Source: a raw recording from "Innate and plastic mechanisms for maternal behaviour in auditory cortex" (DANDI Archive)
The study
Mouse pups away from the nest emit ultrasonic distress calls, and virgin females can learn to retrieve them while co-housed with a mother and litter. The authors imaged calcium in excitatory or inhibitory neurons of the auditory cortex of female mice while playing pure tones, pup calls, and calls morphed to be faster or slower, to ask how much sensitivity to calls is innate and how experience and oxytocin shape it.

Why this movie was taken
It is one of many recordings in the collection, not chosen for what it shows, and may be uneventful. It shows the right auditory cortex in vivo of mouse EV86 (C57BL/6), a pup-experienced virgin female. Two-photon imaging of a calcium indicator (name not recorded) in excitatory neurons; a cell brightens as calcium rises with firing. Pup calls with changed intervals between syllables were played; the session label includes 71b, listed as a prototypical call, but sound times are not stored. One grey panel, 232 frames about 0.26 s apart, 0 to 59.14 s, an excerpt (raw frames 921-1154 of 2020). Running mean of 3 frames (0.8 s) and slight spatial smoothing blur brief events; fixed contrast; no motion or bleaching correction, so the image may shift. Scale not recorded; orientation may be rotated or mirrored.

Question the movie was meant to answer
Do excitatory neurons change in brightness while morphed calls are played, and if so which ones, when and how often?

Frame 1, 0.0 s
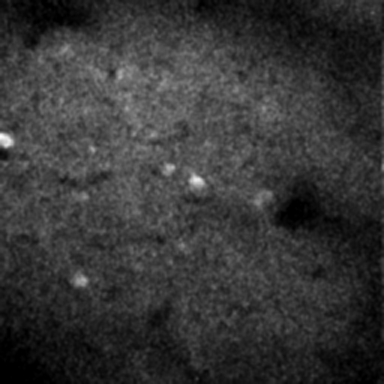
This is a sheet of excitatory neurons in the auditory cortex of a living, pup-experienced virgin female, embedded in a felt of dendrites and axons. When such a neuron fires, calcium enters through voltage-gated channels and binds the indicator; pumps and exchangers then clear it, so in other cortical recordings a burst appears as a fast rise and a decay of about a second. Excitatory cells here typically fire sparsely, because inhibition follows sound-driven input closely. The experiment asks whether they respond to the rhythm of pup calls when the intervals between syllables are altered, a tuning that experience with pups may broaden or sharpen.

At the start, most neurons are probably near resting calcium: few cell bodies stand out from the diffuse glow, which is probably mostly indicator in neuropil. A handful are brighter: one at the edge of the field, one near the centre with a dimmer neighbour, one isolated cell, and a faint one beside a large dark gap. That gap is probably a blood vessel or its shadow, since blood carries no indicator and absorbs light. One frame cannot separate recent firing from high indicator expression or an unhealthy, calcium-loaded cell; only rises and decays will.

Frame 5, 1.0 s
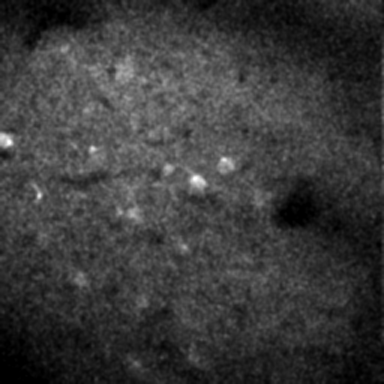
The cortex probably passes through a brief wave of shared activity here. The neuropil, which pools calcium from many axons and dendrites, brightens by about 8% in every part of the tissue by 1.0 s. In other cortex, neuropil signals rise and fall together over hundreds of micrometres (PMC5519560). Single cells join in: beside the bright central neuron, a soma absent at first emerges by 0.5 s and strengthens through 1.0 s, while a short curved process, probably a dendrite or axon, and a patch below the central pair also brighten. Common input, perhaps from a sound, could raise calcium in all of them.

Movement is a weaker explanation. The dark capillary-like streak and other small unlabelled gaps are present from the first frame and stay in place, only gaining contrast as the neuropil around them brightens, so the plane has not moved far. Still, the isolated cell and the soma beside the vessel fade over the same interval and a thin process appears on the central neuron, so a small shift in depth may contribute. The fading cells could instead be clearing calcium after earlier firing. If the newcomer decays alone, that would favour firing; if the whole set reverses together, movement.

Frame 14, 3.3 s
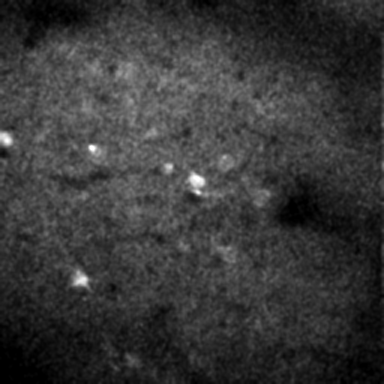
Neurons here probably brighten and dim in a staggered sequence as the shared wave fades, with only small brain movement. The neuropil slowly sinks from its peak. A long, winding process, probably axon or dendrite, lights up by 1.5–1.8 s and is gone by 2.6 s, while the curved process fades. The newcomer beside the central neuron stays bright to about 2.8 s and then dims to a ring, as calcium clearance from the cytoplasm around an indicator-poor nucleus would leave it.

The compact bright spot above the streak is the missed partner: with a rounder, dimmer body attached to it, it climbs from faint to more than twice its starting signal by 3.1–3.3 s, as if calcium rose through a small soma and its process. The isolated cell also brightens in two steps, to about 2 s and again by 3.3 s. By 3.1 s a faint, dark-centred soma appears between the central pair and the vessel.

These different time courses suit separate cells firing and clearing better than one change of plane, and the capillary-like gaps remain. A bright process beneath the central neuron at 2.8–3.3 s and a slight common shift of several cells show that some movement is mixed in. None of this can be tied to a call.

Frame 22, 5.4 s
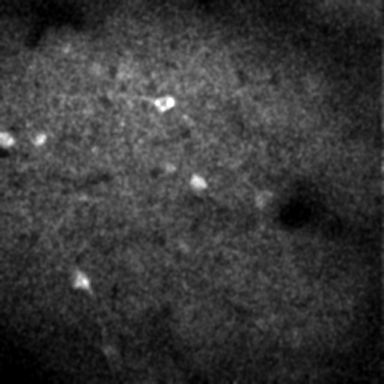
An excitatory neuron above the central pair gives the clearest sign of firing so far. Its soma is a faint ring at 4.4 s, then brightens in place with a process on one side and is the brightest cell by 5.1 s, still bright at 5.4 s. A burst would let calcium into the soma and neighbouring process together, while the nucleus, holding little indicator, stays dark. The 0.8 s averaging would stretch an abrupt onset to about this rise. The central neuron and capillary-like streak change little, arguing against a large jump in depth, but only a decay would settle it.

The compact spot above the streak and its attached body fade steadily after 3.3 s to a faint remnant, and the newcomer beside the central neuron is lost by about 4.4 s; calcium clearance after firing would do this, though slight drift could add. A cell near the edge neuron gradually emerges from about 3.5 s and is still brightening at 5.4 s, through repeated firing or slow drift. The isolated cell dims around 4.1–4.6 s and recovers, showing more of its process; firing could contribute. No call can be assigned to any of this.

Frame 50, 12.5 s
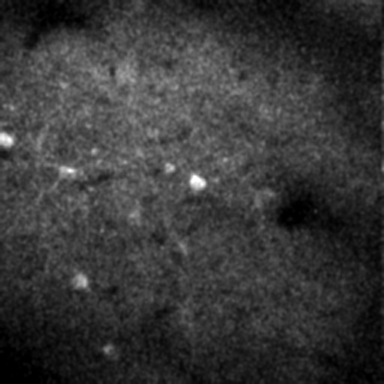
Individual excitatory neurons are probably firing at different times rather than as one group, and one of them fires twice. The neuron above the central pair peaks at about 5.6 s, falls to half within a second and is lost in the neuropil by 8.4 s, while the central neuron and capillary-like streak hold steady. Pumps and exchangers clearing calcium after a burst would do this. Between 9.0 and 9.5 s the same soma brightens again in place with its process, to more than half its first peak, and is gone by 10.8 s: a second burst about four seconds after the first.

The neuron near the edge dims at 6.4–6.7 s, peaks near 7.4 s, shoulders at 10 s and is gone by 11.5 s, so it too probably fires repeatedly. The spot above the streak and its attached body flare at 8.2–8.7 s and fade by 10.2 s, with the newcomer beside the central neuron faintly returning at the same moment. The long winding process reappears near 7.7 and again at 9.5–9.7 s, suggesting an axon or dendrite that is repeatedly active.

The neuropil rises by about 5% almost everywhere near 11.5 s. By 12.5 s a compact body with radiating thin processes has lit up beside the streak, as if calcium rose through a neuron and its dendrites. The isolated cell's slow dimming suits slight drift. No call can be matched to any of this.

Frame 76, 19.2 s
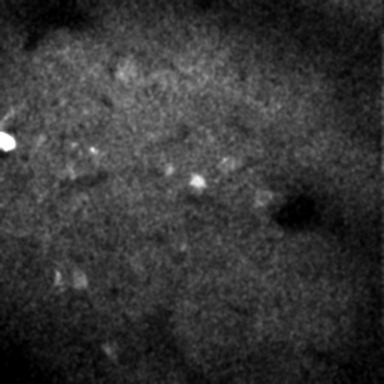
Several excitatory neurons probably fire here in turn. The neuron beside the capillary-like streak peaks near 13 s, loses its radiating processes by 13.6 s and its soma by 14.8 s, as expected after a burst: thin dendrites, with more membrane per volume, generally clear calcium faster than the soma. The compact spot above the streak peaks at 14.8 s with its attached body, nearly vanishes by 16.9 s and is bright again at 19.2 s. This recurrence suggests repeated activity in a small cell.

The bright neuron at the field's edge is the strongest event. It is steady until about 17.7 s, steps up in brightness between 17.9 and 18.9 s until its soma saturates the display, and shows a process by 19.2 s. The dark gap beside it and the central neuron stay in place, so sideways movement is unlikely, and calcium entry through soma and dendrite fits best. The newcomer beside the central neuron also returns faintly by 19.2 s.

The central neuron dims by about a fifth after 18 s, by slight drift or falling calcium. Beside the isolated cell, a narrow neighbour emerges by 16.9 s and peaks near 18.4 s as that cell fades, which could be drift or firing. No call can be assigned.

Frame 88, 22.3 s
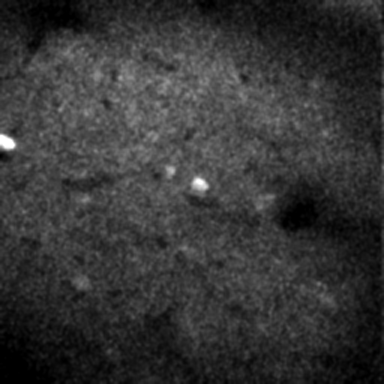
A few active cells clear their calcium here, and then a weak shared wave passes through the tissue, while the edge neuron holds its calcium high. Between 19.7 and 20.7 s the compact spot above the streak, the newcomer beside the central neuron and the narrow neighbour of the isolated cell all fade, and a diffuse soma farther up fades more slowly. The neuropil is slightly below its usual level everywhere by 20.2 s, so the cells and the tissue around them are quiet together.

At 21.2 s the neuropil rises by about 3% in nearly every part of the field, and the long winding process seen twice before, with a second thin process, stands out far above the central pair and is almost gone by 22.3 s. The return of the same process in the same place suits brief activity in an axon or dendrite.

Small brain movement is also real: the central neuron and the large vessel shift together by a small fraction of a soma, and the central neuron dips near 20.5 s. The probable capillaries, however, keep their places and contrast, so a large change in depth is unlikely.

The edge neuron loses its process by about 20.2 s, as faster dendritic clearance would produce, but its soma stays near its peak to the end. A change held for over three seconds points to continued firing or slow clearance. No call can be assigned.

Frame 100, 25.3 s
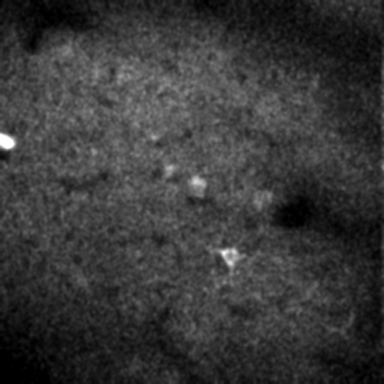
An excitatory neuron between the central pair and the vessel probably fires a burst near the end of this interval, as part of a regional rise in activity. Its soma is a faint patch at 22.8–23.3 s, sinks into the neuropil by 24.3 s, then brightens sharply in the same place between 24.8 and 25.3 s. The triangular soma, dark centre and thin processes leaving its corners suit a pyramidal cell, with calcium rising in cytoplasm and proximal dendrites while the indicator-poor nucleus stays dim. The neuropil around it and beyond it rises at the same time, by about 15–20%, while neuropil elsewhere does not, and a thin curved process lights up farther away. A local population burst explains this better than movement of the whole plane. A decay in place would strengthen the case.

The ringed soma that appears well above the central pair at 24.1–24.6 s and is gone by 25.3 s is the same neuron that burst near 5 and 9.5 s, now weakly active or briefly better centred.

The edge neuron's calcium sags from 22 s to a low at 24.3 s, still above its early level, and climbs back by 24.8 s, suggesting a fresh bout of spikes. The isolated cell fades and the central neuron dims and changes outline, so slow drift may be mixed in. None of these cells can be linked to a call.

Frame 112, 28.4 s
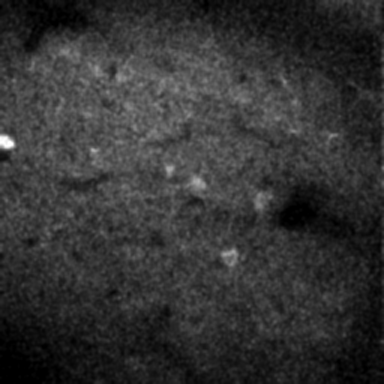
The triangular neuron probably fires again after its first burst, although small movement may contribute to the dip between. Its soma stays bright to 25.9 s, dims with its processes by 26.4–26.6 s, then brightens again by 27.4 s with a thin process at its lower corner, as renewed calcium entry would produce. But at 26.4–26.9 s its dark nucleus fills in, as if the plane briefly cut the soma off-centre, and a faint soma far below brightens at nearly the same times, so two separate bursts are not certain. That distant partner could share input or share the movement.

The last dimming is better evidence of calcium clearance: between 27.9 and 28.4 s the soma fades to a ring with its nucleus still visible and loses its process, while the soma beside the vessel holds steady. This is the decay in place that the flash needed. The neuropil sinks everywhere by 28.4 s, as if the tissue had become quieter.

The central neuron reaches about a third of its brightness at 18 s, while its smaller neighbour and the nearby streak hardly change. A slow fall in calcium would do this, or a soma drifting off its brightest level.

Beyond the vessel, several thin processes emerge together by 27.9 s, either active or newly in plane. The compact spot above the streak returns at 27.4 s, again either activity or drift. No call can be assigned.

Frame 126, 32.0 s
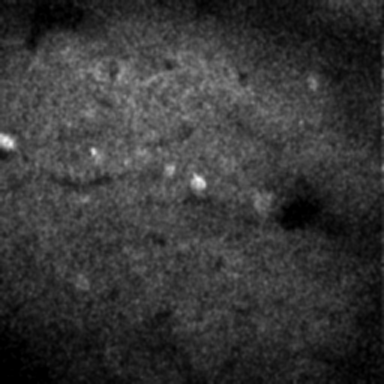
The cell at the compact spot above the streak probably fires a sustained burst. From a faint point at 28.9 s it brightens to a peak at about 30 s, and its dimmer, rounder attached body follows at 30.7 s; both fade by 32.0 s. The streak and the central pair's smaller cell hold steady, so calcium entry followed by clearance fits better than drift. The rise outlasts the 0.8 s averaging, suggesting several spikes. The attached body makes a small soma with a bright process, or a soma cut at its edge, likelier than an isolated neurite.

The triangular neuron dims further at 28.9 s, partly recovers by 29.7–30.2 s and is gone by 32.0 s. That rebound could be weak renewed firing, and it overlaps the compact spot's burst.

The edge neuron's raised calcium, held since about 19 s with one brief sag, runs down slowly and reaches its early level by 32.0 s. Nearly thirteen seconds is far too long for one burst, so it probably kept firing.

Depth may shift slightly near the end: as the triangular neuron vanishes, the isolated cell and another faint soma far from it emerge, and the central neuron brightens and shows a short process, which could also be firing. No call can be assigned.

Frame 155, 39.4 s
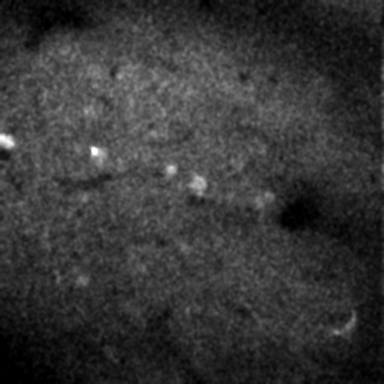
Several neurons become active again at different times, with one brief shared moment near 35 s. The edge neuron's calcium climbs again between 32.3 and 33.0 s, after it had returned to its early level, and then declines over about five seconds: a second bout of firing.

The soma beside the central neuron that first lit up at 1 s brightens sharply at 34.6–35.1 s and falls to half by 35.6 s, as a short burst would. At 34.8 s a distant curved process brightens too, and the neuropil rises by a few percent in every part of the field. Shared input, perhaps sound-driven, could do this.

The cell at the compact spot above the streak fades to a faint point by 33.3 s and stays weak through 36.6 s, then brightens from 36.9 s while the streak looks unchanged, which favours calcium entry. By 39.4 s it is brighter still and its rounder attached body returns. By then the central neuron has dimmed into a broader, patchy soma with a process below it, and the soma beside the vessel looks like two small bodies, so slight depth movement may add to the final brightening.

The isolated cell brightens by 33.3 s, peaks near 36.6 s and fades by 39.4 s, too slowly for a single brief burst; repeated firing or drift would fit. The curved process returns at 38.7–39.4 s. No call can be assigned.

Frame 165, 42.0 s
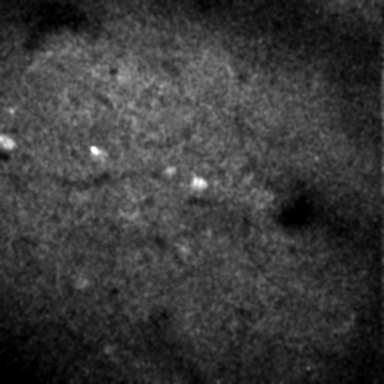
A shared wave of activity probably builds at the end of this interval, after two seconds of mixed, small changes. By 41.8 s the neuropil is about 6% brighter in every part of the field, as expected if many axons and dendrites take up calcium together. At 42.0 s faint arcs high in the tissue and a faint ring below the streak emerge with it; they could be active processes, or structures brought in by a slight change of depth, since the soma beside the vessel blurs.

Before that, the central neuron regains a compact, bright soma between 39.4 and 40.7 s, while its smaller neighbour dims and the round body attached to the compact spot fades after 40.2 s. Movement could swap them this way, but the two cells could also be changing calcium independently, because the nearby streak keeps its place and contrast.

The compact spot itself stays bright throughout. Having been bright since about 36.9 s, it outlasts the clearance expected after one brief burst, so its cell either keeps firing or holds raised calcium.

The distant curved process fades gradually from 40.2 s and is almost gone by 42.0 s, as calcium clearance or departure from the plane would produce. No call can be assigned.

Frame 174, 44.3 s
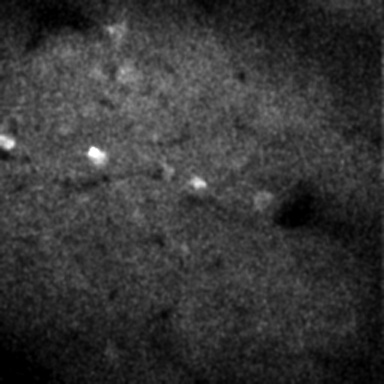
The shared wave peaks near 43 s and drives or accompanies firing in several cells. The neuropil reaches about 7% above its usual level everywhere at 43.0 s and drops below it by 44.3 s. Within that window, scattered somata below the streak, including the isolated cell, brighten by 42.5–43.0 s and fade by 44.3 s, and near the upper edge a soma with short processes emerges by 42.8 s, peaks at about 43.7 s and begins to fade. Common input explains their coincidence well. A sound could supply it, but so could spontaneous cortical activity.

The cell at the compact spot above the streak gains calcium through its soma in the same window: its attached round body stays dim to 42.5 s, then doubles by 44.0 s while the central neuron is still bright, making one plump soma. Renewed or continuing spikes fit this onset. It remains bright at 44.3 s, after the others and the neuropil have fallen, so its firing outlasts the wave or its clearance is slow.

The thin arcs vanish and the soma beside the vessel rounds up, so a small depth shift probably accompanies the wave, but probable capillaries do not sharpen or disappear. The central neuron and its smaller neighbour dim after about 43.5 s, through either cause. No call can be assigned.

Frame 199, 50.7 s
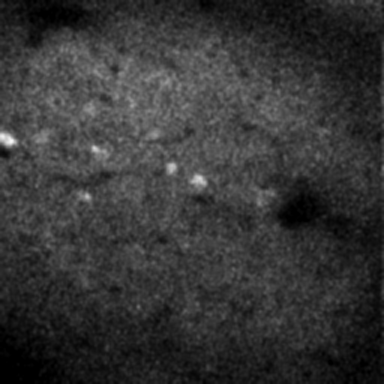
The cell at the compact spot above the streak probably clears the calcium it had held since about 36.9 s. Its soma and attached body are still bright at 45.3 s, then fade together from 46.3 s to a faint remnant by 48.6 s, while the central neuron stays bright and the streak remains. Slowing or ending of spikes, with pumps and exchangers catching up, fits better than movement. A full return to rest soon after firing also makes permanent calcium overload unlikely.

Its rebound at 49.7 s is less convincing as a burst: the central neuron and its smaller neighbour dim at that moment and recover by 50.7 s as the spot fades, the opposing pattern that suggests depth movement.

A small cell below the streak, faint since 45.3 s, brightens by 50.7 s, either firing or better centred in the plane. The soma near the upper edge is lost by 46.3 s, and a distant curved process shows briefly at 45.3 s; both could be active or drifting. No call can be assigned.

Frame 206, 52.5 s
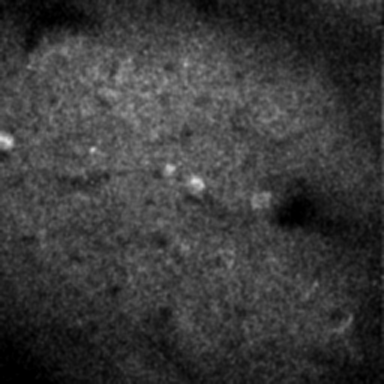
A new wave of shared activity and a small shift in depth arrive together at the end of this interval, after a quiet start. Until 51.7 s no neuron shows a convincing new burst and the neuropil is slightly below its usual level. The small cell below the streak, bright at 50.7 s, fades over about a second and is nearly lost by 51.7 s; calcium clearance after brief firing would look like this, though a diffuse soma near the edge neuron fades alongside it, so slight drift is possible. The cell at the compact spot loses its attached body by about 51.2 s and shrinks to a small point, again suiting clearance.

By 52.5 s the neuropil has brightened in every part of the field, by nearly a fifth in the region far below the vessel, where a curved process and a shorter one emerge. Many axons and dendrites there are probably active at once.

Movement is also better supported here than before: from 52.0 s the central neuron becomes rounder, the soma beside the vessel resolves into a pale ring with a dimmer centre, probably its indicator-poor nucleus, and the streak partly breaks up. A change of a few micrometres could do this without carrying the capillaries out of the plane, and it may contribute to the newly visible processes. No call can be assigned.

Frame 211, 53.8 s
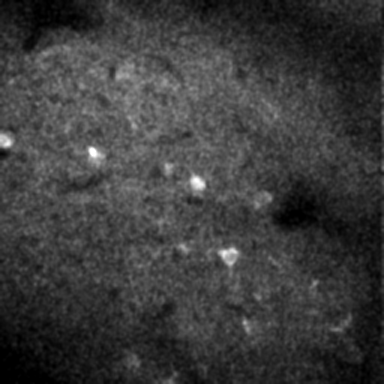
Two excitatory neurons probably fire at nearly the same time here, within a wave of raised activity that is strongest in their part of the cortex. The triangular soma, probably the pyramidal cell that flashed near 25 s, emerges as a faint ring by 52.7–53.0 s while the streak changes shape, so a small shift in depth may help its first appearance. From 53.2 to 53.8 s its outline and dark nucleus hold while its cytoplasm, corners and a thin lower process brighten to more than double, which fits calcium entry better.

The cell at the compact spot brightens from 53.2 s, and its attached body, still dim at 53.2 s, rises about threefold by 53.8 s while the central neuron stays bright.

The neuropil stays above its usual level everywhere, and by nearly a fifth far below the central pair, where short processes and the distant curved process are also bright. Cells, processes and neuropil rising together suit shared input. The same coincidence could be exaggerated by depth, since the soma beside the vessel dims, but movement alone would not brighten every region at once. No call can be assigned.

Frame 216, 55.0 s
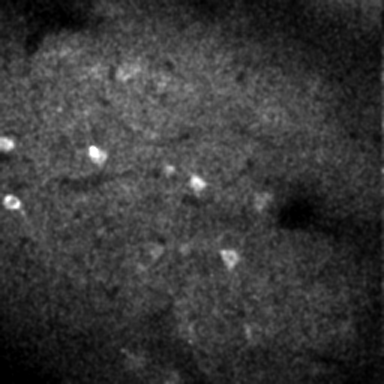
The strongest shared wave of the recording peaks here, and an excitatory neuron near the edge neuron bursts as it passes. At about 54.2 s the neuropil is some 14% brighter on average, rising in every part of the field and by a third in one region below the central pair. The triangular neuron, a short process far below it and the faint soma at the lower margin all peak within the same half second, as expected if many excitatory cells share an input.

The new cell follows. Nothing marks its place at 54.0 s, but a faint ring appears at 54.3–54.5 s and is among the brightest somata by 55.0 s, with a thin dendrite or axon now visible leaving it. Its outline and dark nucleus hold while the cytoplasm brightens, as calcium entry would produce; the 0.8 s averaging would stretch even an abrupt onset to about this rise. The central neuron stays steady. A decay in place would decide.

The cell at the compact spot gains a fuller, brighter soma by 54.3–54.5 s. A thin process above it shows from 54.0 s and is lost by 55.0 s while the soma stays bright, consistent with faster clearance in a fine neurite if it belongs to this cell.

The triangular neuron and the distant short processes dim by 55.0 s as the neuropil falls, which suits early clearance, with slight drift possible. No call can be assigned.

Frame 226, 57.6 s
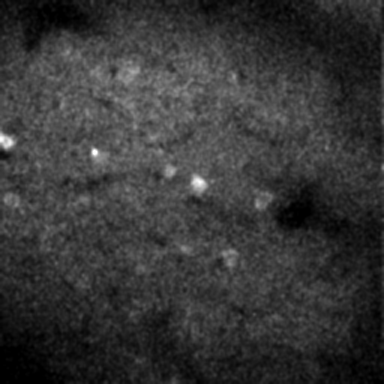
The neuron near the edge neuron probably clears its calcium, supplying the decay that its burst needed. Its soma falls to less than half within about 0.8 s of its peak, loses its process by 55.6 s, and is almost lost by 56.8–57.1 s. At 57.3–57.6 s a faint ring with a darker centre brightens slightly in the same place, so the cell is still near the plane and may have fired a few further spikes. Its shape blurs at 55.6–56.3 s, so slight movement may have made the fall look faster.

The cell at the compact spot loses its attached body slowly, leaving mainly a small point by 57.6 s while the central neuron stays bright. Clearance fits, perhaps slowed by a few further spikes.

The triangular neuron has lost about two-fifths of its peak signal by 55.8 s, brightens a little with crisp corners at 56.3 s, then fades to a faint outline by 57.6 s. Clearance interrupted by brief renewed firing would do this. Its nucleus fills in at 56.8 s as the streak lengthens, implying a small depth shift as well.

The neuropil is back near its usual level by 56 s, so the shared wave ends before these cells have cleared. The staggered decays argue against movement alone, but no call can be assigned.

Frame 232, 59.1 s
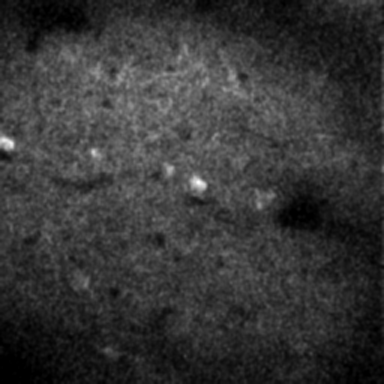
The recently active cells finish clearing their calcium while a set of fine processes becomes active again. The ring near the edge neuron and the triangular neuron's outline sink into the neuropil by about 58.6 s. Neither cell could be seen before its own activity began, so merging with the neuropil is what a return to resting calcium should look like. The compact spot holds until 58.4 s, then dims steeply by 59.1 s while the central neuron stays bright, which also fits clearance.

From 58.1 s thin processes emerge high in the tissue and persist. They lie where the long winding process lit up near 2, 8, 10 and 21 s, so the same axons or dendrites are probably active once more. The isolated cell, faint for several seconds, brightens by 58.4 s and then fades in part, and a small soma below it follows. The soma beside the vessel becomes patchy, so slight depth movement may be mixed in, but the probable capillaries keep their places.

Over the whole excerpt, a few neurons probably fire sparsely, some repeatedly, and at several moments many cells and the neuropil rise together. Without sound times none can be called call-responsive.

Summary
Firing admits calcium through voltage-gated channels, brightening an excitatory neuron's soma and dendrites; pumps and exchangers then clear it. Most neurons stayed near the neuropil level, as sparse firing in auditory cortex predicts (PMC2214813), and a few probably fired in turn. The neuron above the central pair burst at about 5.5 s and again, more weakly, at 9.5 s. The neuron beside the capillary-like streak peaked near 13 s and was gone by 14.8 s. The edge neuron's calcium jumped near 18.5 s, stayed high until about 31 s and climbed again at 33 s. A triangular, probably pyramidal, neuron brightened at 25.5, 27.4 and 54.2 s. The soma beside the central neuron lit up at 1–3 s and again at 35.1 s. A neuron near the edge neuron burst at 55.0 s and was nearly lost by 57 s. The cell at the compact spot was active repeatedly, with a long elevation from about 36.9 to 46.3 s.

Activity was also shared. The neuropil brightened across essentially the whole field near 1, 11.5, 21, 35, 42–43, 52.5 and, most strongly (about 14%), 54.2 s, and near 25.4 s around and beyond the triangular neuron; several somata and processes lit up with it. Probable capillaries stayed visible throughout, so the plane did not move far; small shifts, best supported near 42 and 52–53 s, still blur the smaller changes.

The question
The movie answers this partly. Excitatory neurons do change in brightness, and at least seven somata do so in ways that fit firing better than movement. The clearest are the neuron near the edge neuron (one burst), the neuron beside the streak (one), the neuron above the central pair (two), the edge neuron (two long bouts) and the cell at the compact spot (several episodes, including 3.3, 8.4, 14.8, 30–31 and 54–55 s). The triangular neuron's episodes (24.8–28.4 and 53.2–57.6 s) are probable, but a distant faint soma rises and falls with it, so shared input or movement may shape them. In another recording of the same field in this mouse, the same capillaries are in view and neurons at these two cells' places light up at other times, which supports firing. Exact counts remain unsafe. The neuropil waves could be sound-driven, but similar ones occur in the other recordings at no common interval. Without sound times, the movie cannot show whether any neuron responded to calls or to altered syllable intervals.

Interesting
1. The edge neuron held raised calcium for over ten seconds, and the cell at the compact spot for about nine before fading by 48.4 s. This could be sustained spiking or slow clearance; permanent overload is unlikely, since both recovered. In sound-trained mice, a sparse set of layer 2/3 auditory neurons fires prolonged bursts to the learned sound (PMC7459331), but nothing here shows that these cells do so. Confidence in firing is moderate. Cell-attached recording during imaging with known sound times would test it.

2. At 54.2 s the neuropil, the triangular neuron, the cell at the compact spot and distant processes rose together, and the neuron near the edge neuron followed within a second. They may share input; neuropil elsewhere in cortex carries such coherent signals (PMC5519560). Confidence that activity was shared is moderate, that sound caused it low, because a small depth shift preceded it. Motion-corrected traces over all 2,020 frames, aligned to call times, would test it.

3. The central neuron was bright throughout but fell to about a third of its level by 27 s and recovered by 33 s, while its smaller neighbour hardly changed. It might fire tonically with a pause, or express much indicator and drift in depth; filled nuclei accompany abnormal signalling in other studies (PMC9699699), but this cell's nucleus cannot be judged here. Confidence in the cause is low. A depth stack and a calcium-independent reference signal would distinguish these.

